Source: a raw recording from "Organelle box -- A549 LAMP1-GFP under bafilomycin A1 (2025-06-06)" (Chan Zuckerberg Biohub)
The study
Live A549 human lung adenocarcinoma cells, endogenously GFP-tagged at LAMP1 (a lysosome marker), received bafilomycin A1 (5 or 50 nM), which blocks lysosomal acidification, or DMSO vehicle, about 3 h or 20 h before imaging. Each of the six conditions has one well and nine fields, each imaged four times on a spinning-disk confocal.

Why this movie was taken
It is one field of well 02 (uninfected, 5 nM bafilomycin A1 given 20 h before the first frame), part of this dose and time comparison; it was not chosen for what it shows. Top left: LAMP1-GFP. Top right: brightfield, one plane. Bottom left: nuclear stain. Bottom right: merge, GFP green and nuclei magenta. Scale 0.349 µm per pixel. The four frames are at 20, 21.65, 22.65 and 23.65 h after treatment, so cells may move, divide or detach unseen between them. There is no pre-treatment frame. GFP is a maximum projection that may miss part of the cell depth. Fluorescence has gamma 0.7 and fixed contrast; bright parts can saturate. Bleaching, drift and focus are uncorrected. Fields of one well may overlap and are not independent replicates.

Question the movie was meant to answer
How do LAMP1-GFP distribution and brightness, cell shape and nuclei look 20 to 24 h after 5 nM bafilomycin A1, and do they change between frames?

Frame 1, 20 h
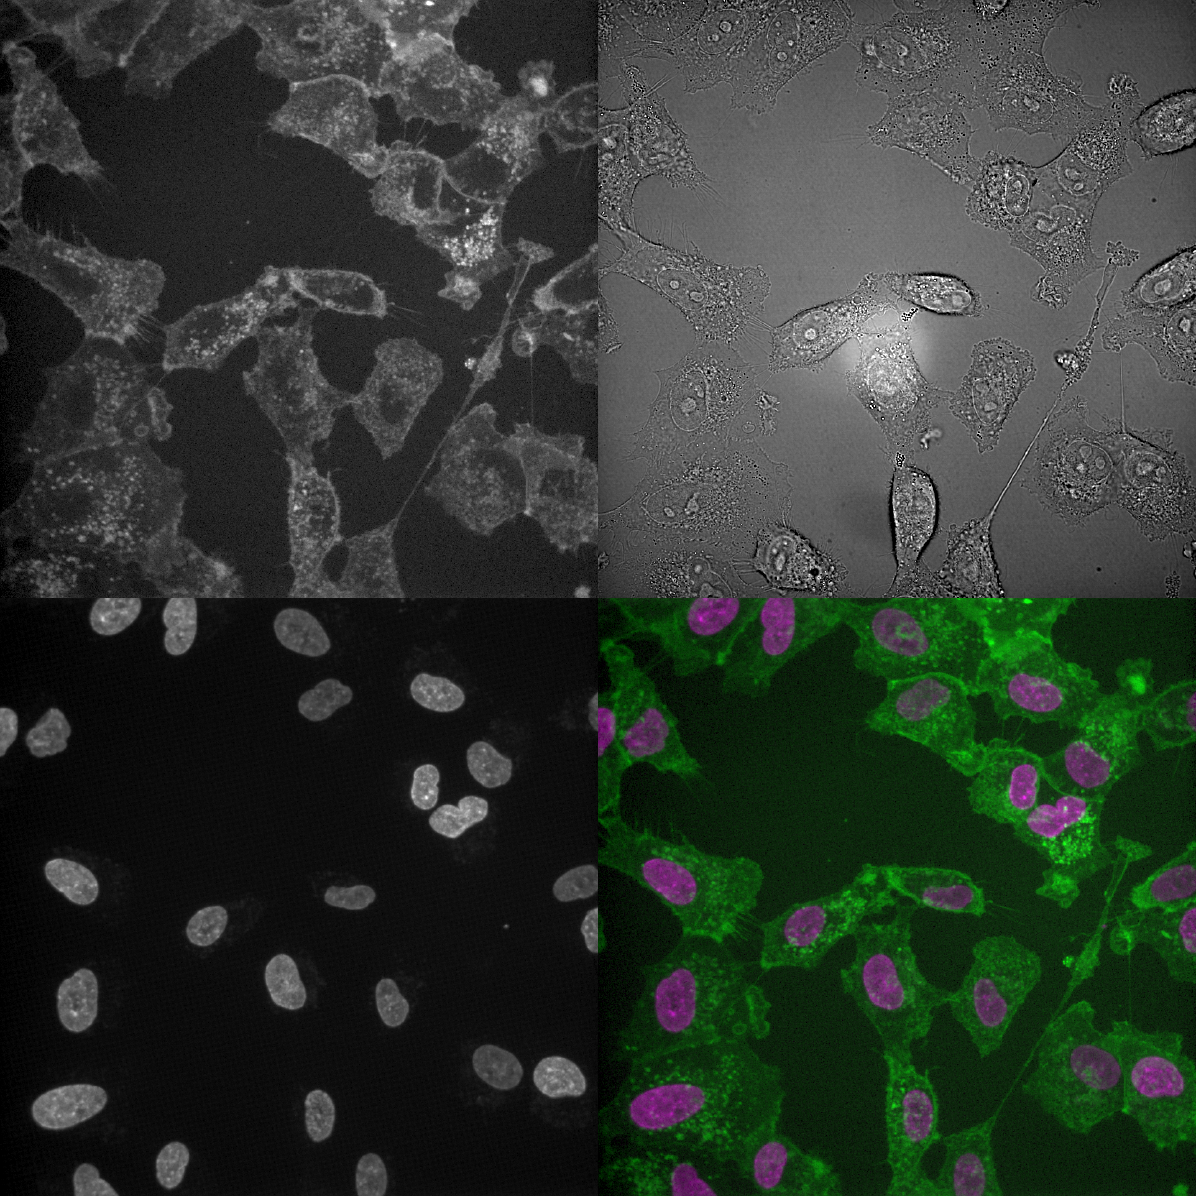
These A549 cells carry GFP on LAMP1, a heavily glycosylated protein of the late endosome and lysosome membrane. Normally the V-ATPase pumps protons into these organelles, activating hydrolases that digest endocytosed and autophagic cargo. Bafilomycin A1 blocks the pump; in other cells, this slows degradation and autophagic flux, and lysosomes often swell or accumulate. The experiment asks what 5 nM does after 20 h. LAMP1-GFP reports where the membrane protein is and roughly how much there is, not luminal pH, so pump inhibition itself is not seen here.

The cells are alive-looking and mostly well spread, with lamellae, fine filopodia or retraction fibres, and one very long, thin process. LAMP1 marks scattered cytoplasmic puncta, but also a diffuse haze, cell borders and the fine protrusions, so some of it probably sits at the plasma membrane, through lysosome exocytosis or newly made LAMP1 trafficking via the surface. Cells differ: one beside a deeply notched nucleus packs large, bright puncta together, while its neighbours hold small, dispersed ones. The cytoplasm is granular in brightfield. Nuclei are mainly smooth ovals without fragmentation, arguing against widespread apoptosis. Without an untreated frame, none of this can yet be assigned to the drug.

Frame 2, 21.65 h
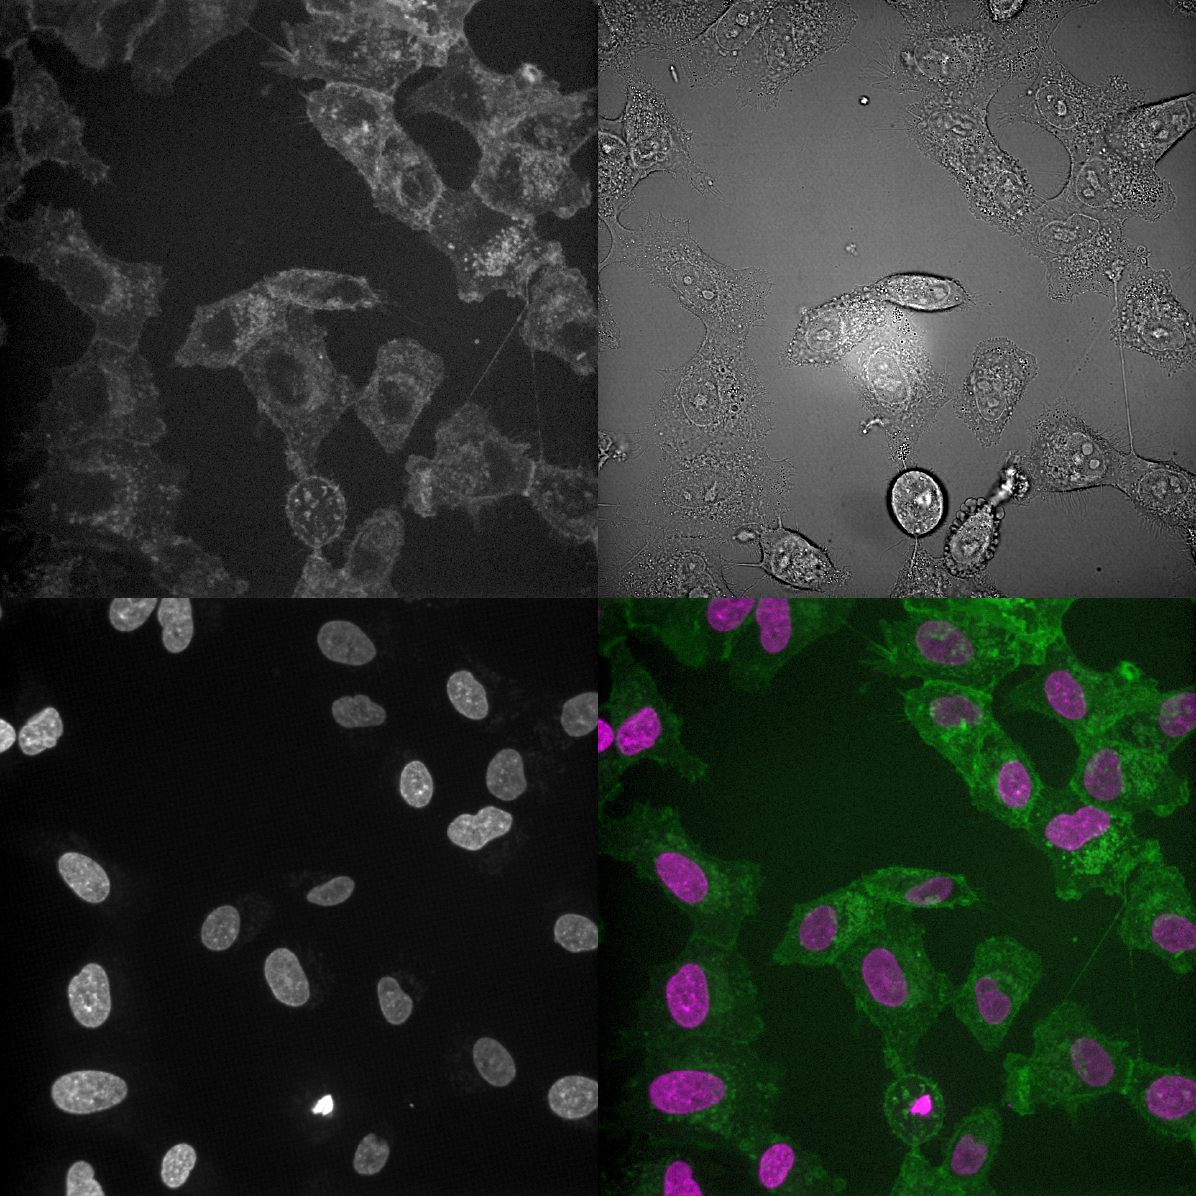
One cell has rounded up and condensed its chromatin: the slender, attached cell with an oval nucleus is now a smooth sphere, tethered by thin strands, around a very bright chromatin mass whose core is only about 7 by 5 µm. Mitotic entry would fit the rounding, the interval and the absence of blebs or nuclear fragments, with LAMP1 puncta scattered around the chromatin. A small wedge that forms no plate suits a pyknotic, dying cell equally well, so I leave it open; daughters or fragments would decide.

Nearby, the cell with the very long process has lost it and now has a margin of rounded blebs and a refractile stump. A fine LAMP1-bearing thread lies along part of the old course, so the process probably retracted and left a fibre. Its nucleus is unfragmented but has a shallow notch facing the stump side. Other cells shift and reshape, so motility persists.

LAMP1 is dimmer, most strongly in the cells on the left, whose bright signal falls to about 62% against about 80% elsewhere. The neighbouring field also images that left third, so its cells received extra light and probably bleached more. The cell with the notched nucleus keeps its dense cluster, and no general swelling or new accumulation appears.

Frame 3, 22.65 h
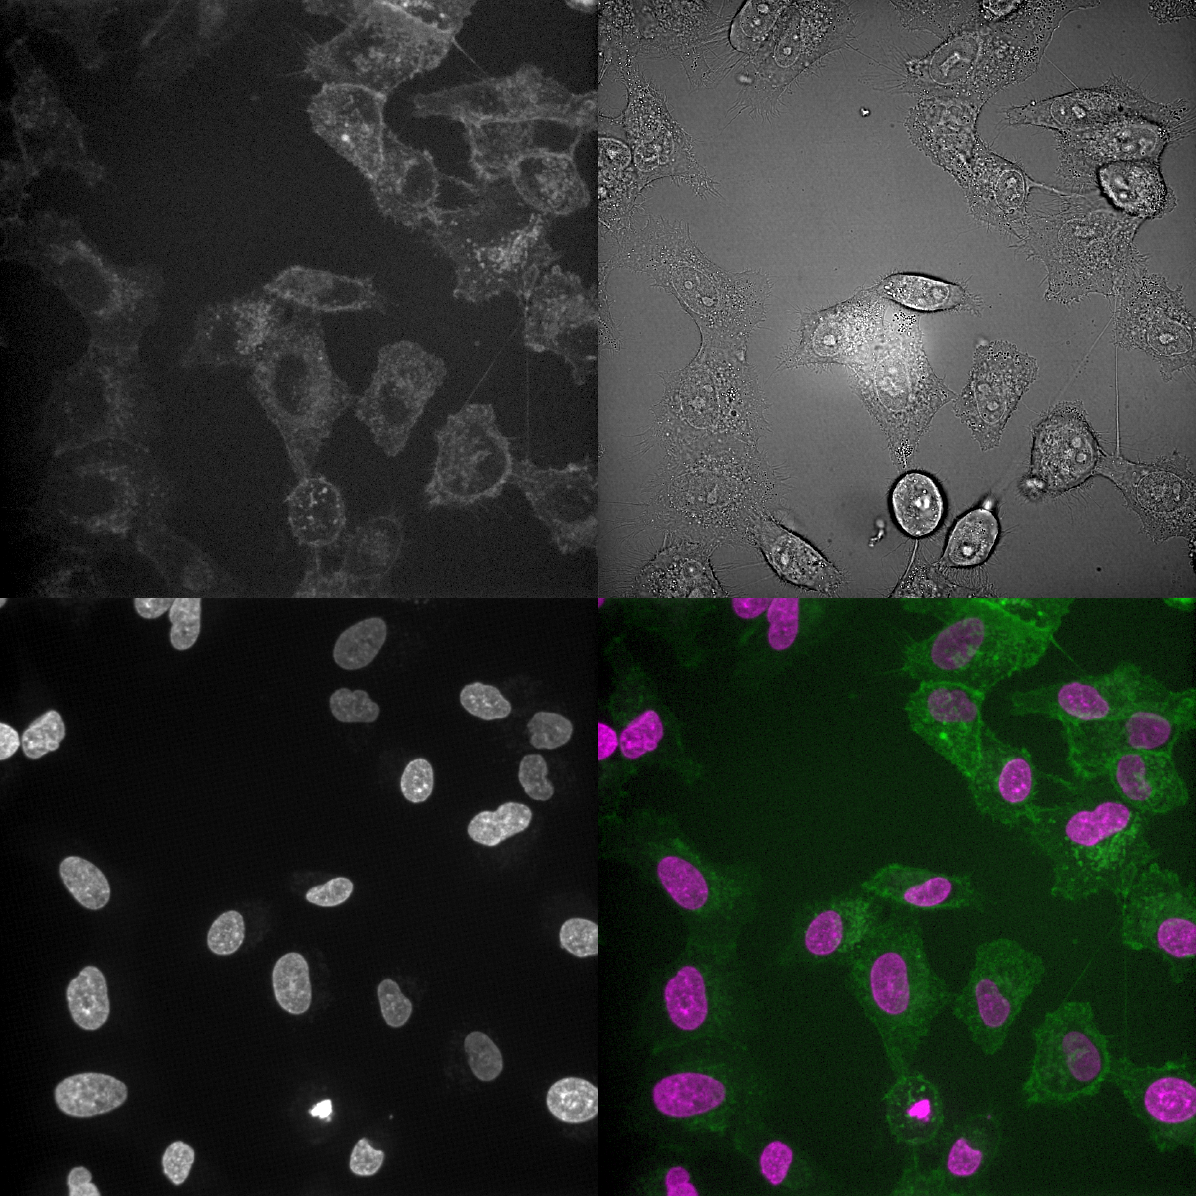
The rounded cell has neither divided nor fallen apart. An hour later it is still a smooth sphere with LAMP1 puncta around the same small, wedge-shaped, intensely stained chromatin mass. In another lung cancer line a control cell passed through mitosis in about 30 min [PMC7893169], so the lack of an aligned plate or separating chromatids counts against normal mitosis. Pyknosis and mitotic delay are now the plausible readings.

Its neighbour with the beaded margin has become smooth-edged and compact. The beads were probably reversible blebs, driven by cortical contraction; its nuclear notch has meanwhile deepened, with LAMP1 signal beside and in the hollow. Two other cells have drawn in: one near the stump, with a knobbly edge, and one in the upper right cluster, where a nucleus is now more indented and LAMP1 lies in the hollow. Their chromatin is not condensed.

LAMP1 dims further, to just under half its 20 h level in the cells on the left and about two-thirds elsewhere, roughly as expected if the left cells, which the neighbouring field also images, bleach about twice as fast. Protein loss is not needed to explain it. Nuclear stain instead brightens in several spread cells whose nuclei have not shrunk, probably through continuing dye uptake rather than chromatin condensation. The notched-nucleus cell keeps its cluster.

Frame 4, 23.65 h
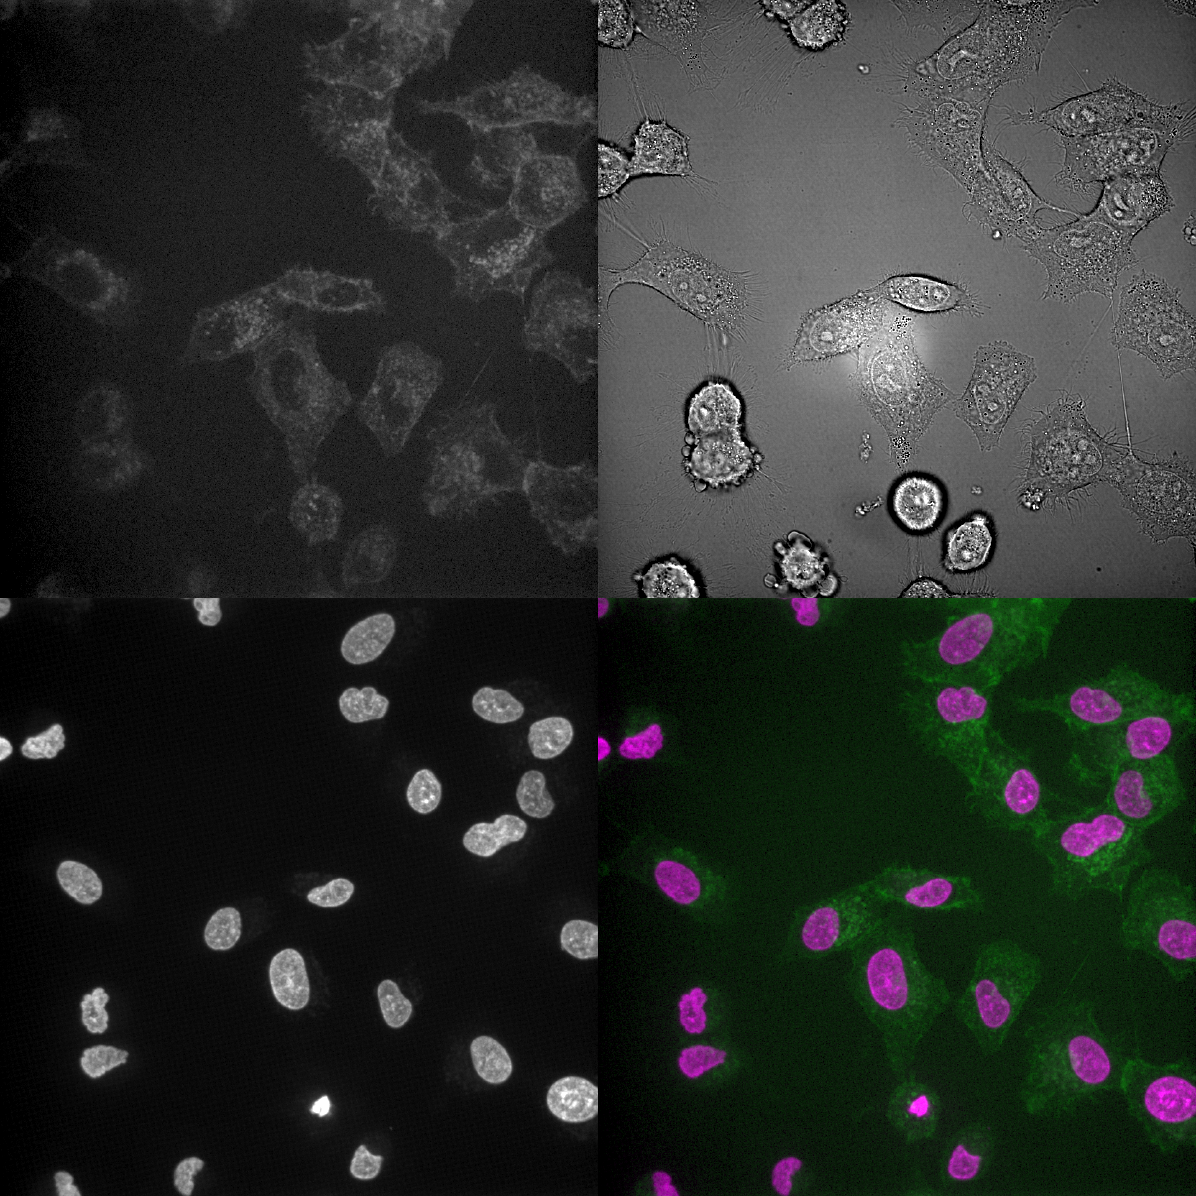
Contraction now sweeps through most cells on the left, with more at the top and bottom margins. In an hour, several that were flat have rounded into refractile, blebbing bodies on long retraction fibres. Two neighbours at lower left have collapsed against each other, and their large oval nuclei are crumpled to about half their area, from roughly 260 and 310 to 130 µm² each. Probably actomyosin tension rose while adhesions gave way, so the nuclei lost the stretch that kept them flat. Blebbing with nuclear shrinkage suits early apoptosis, but the chromatin is neither fragmented nor intensely condensed, so stressed detachment remains possible.

Most cells on the right stay spread, and the one near the stump has re-flattened. The left cells were also lit while the adjoining field was imaged, and their LAMP1 has bleached most, so phototoxicity is a strong candidate for the split. Bafilomycin is not required: in a 20 h vehicle field most cells round and bleb over the same hours.

The rounded cell still holds its chromatin mass, little changed after at least two hours, so death now looks likelier than mitosis.

LAMP1 looks blurred in the collapsed cells, where height hampers interpretation. The notched-nucleus cell keeps its cluster, without obvious swelling.

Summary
Lysosomes digest cargo using hydrolases that need acid supplied by the V-ATPase, the pump that bafilomycin A1 blocks. LAMP1-GFP marks late endosome and lysosome membranes, not their pH, so inhibition itself is not visible. At 20 h most of these A549 cells were spread, with scattered LAMP1 puncta, haze and probable plasma-membrane signal; one cell with a notched nucleus held a dense cluster of puncta. By 21.65 h a slender cell had rounded around a small, intensely stained chromatin mass, while a neighbour lost its long process and blebbed. At 22.65 h that neighbour was smooth and compact, and the rounded cell had not divided. By 23.65 h most cells on the left and several at the top and bottom margins had contracted, many blebbing and with crumpled nuclei, two of them shrunk to about half their area, whereas most others stayed spread. The rounded cell's chromatin remained condensed, making death likelier than mitosis, though mitotic delay remains possible. LAMP1 dimmed throughout, most where the neighbouring field added light, but the notched-nucleus cell kept its cluster.

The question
Partly answered. At 20 h LAMP1-GFP is punctate, diffuse and peripheral, varies between cells, and shows no obvious general swelling. Vehicle fields at 3 h and 20 h look more sharply punctate: puncta hold about 30% of their LAMP1 signal, against about 22% in this and two other 5 nM fields from the same well. That hints at a drug-linked shift toward haze and cell edges, but rests on one well per condition. LAMP1 then falls by 23.65 h to about 35% in the left third and 55% elsewhere; vehicle cells dim too, so bleaching is the main reading, with cell height adding to it. Nuclear stain brightens here and in vehicle, probably from dye uptake. Cell shape and nuclei clearly change, yet a 20 h vehicle field collapses at least as widely, so the late contraction cannot be credited to bafilomycin.

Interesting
First, cells collapsed within the same hour mainly in the third of the field that is also imaged with its neighbour, where LAMP1 faded about twice as fast. Accumulated light dose is the strongest candidate, and the vehicle collapse shows the drug is not needed; spreading death signals or local stress remain possible. A graded light dose in vehicle and drug wells without overlapping fields, with annexin V and a caspase reporter, would test it.

Second, the rounded cell held compact chromatin for at least two hours without dividing or fragmenting. It could be dying or arrested in mitosis; I lean moderately toward death. Five-minute imaging with phospho-histone H3, tubulin and cleaved caspase-3 would decide.

Third, the deeply notched nucleus kept a dense LAMP1 cluster beside it in every frame, and two other nuclei became more indented with LAMP1 in or beside the hollow: one in the upper right cluster and one in the cell that had blebbed. Organelles gathered near the centrosome may press on the nucleus, or occupy an indentation made as the cell contracts; the association is clear, its cause a guess. Three-dimensional imaging with centrosome and lamin markers, before and after dispersing lysosomes, could test this.

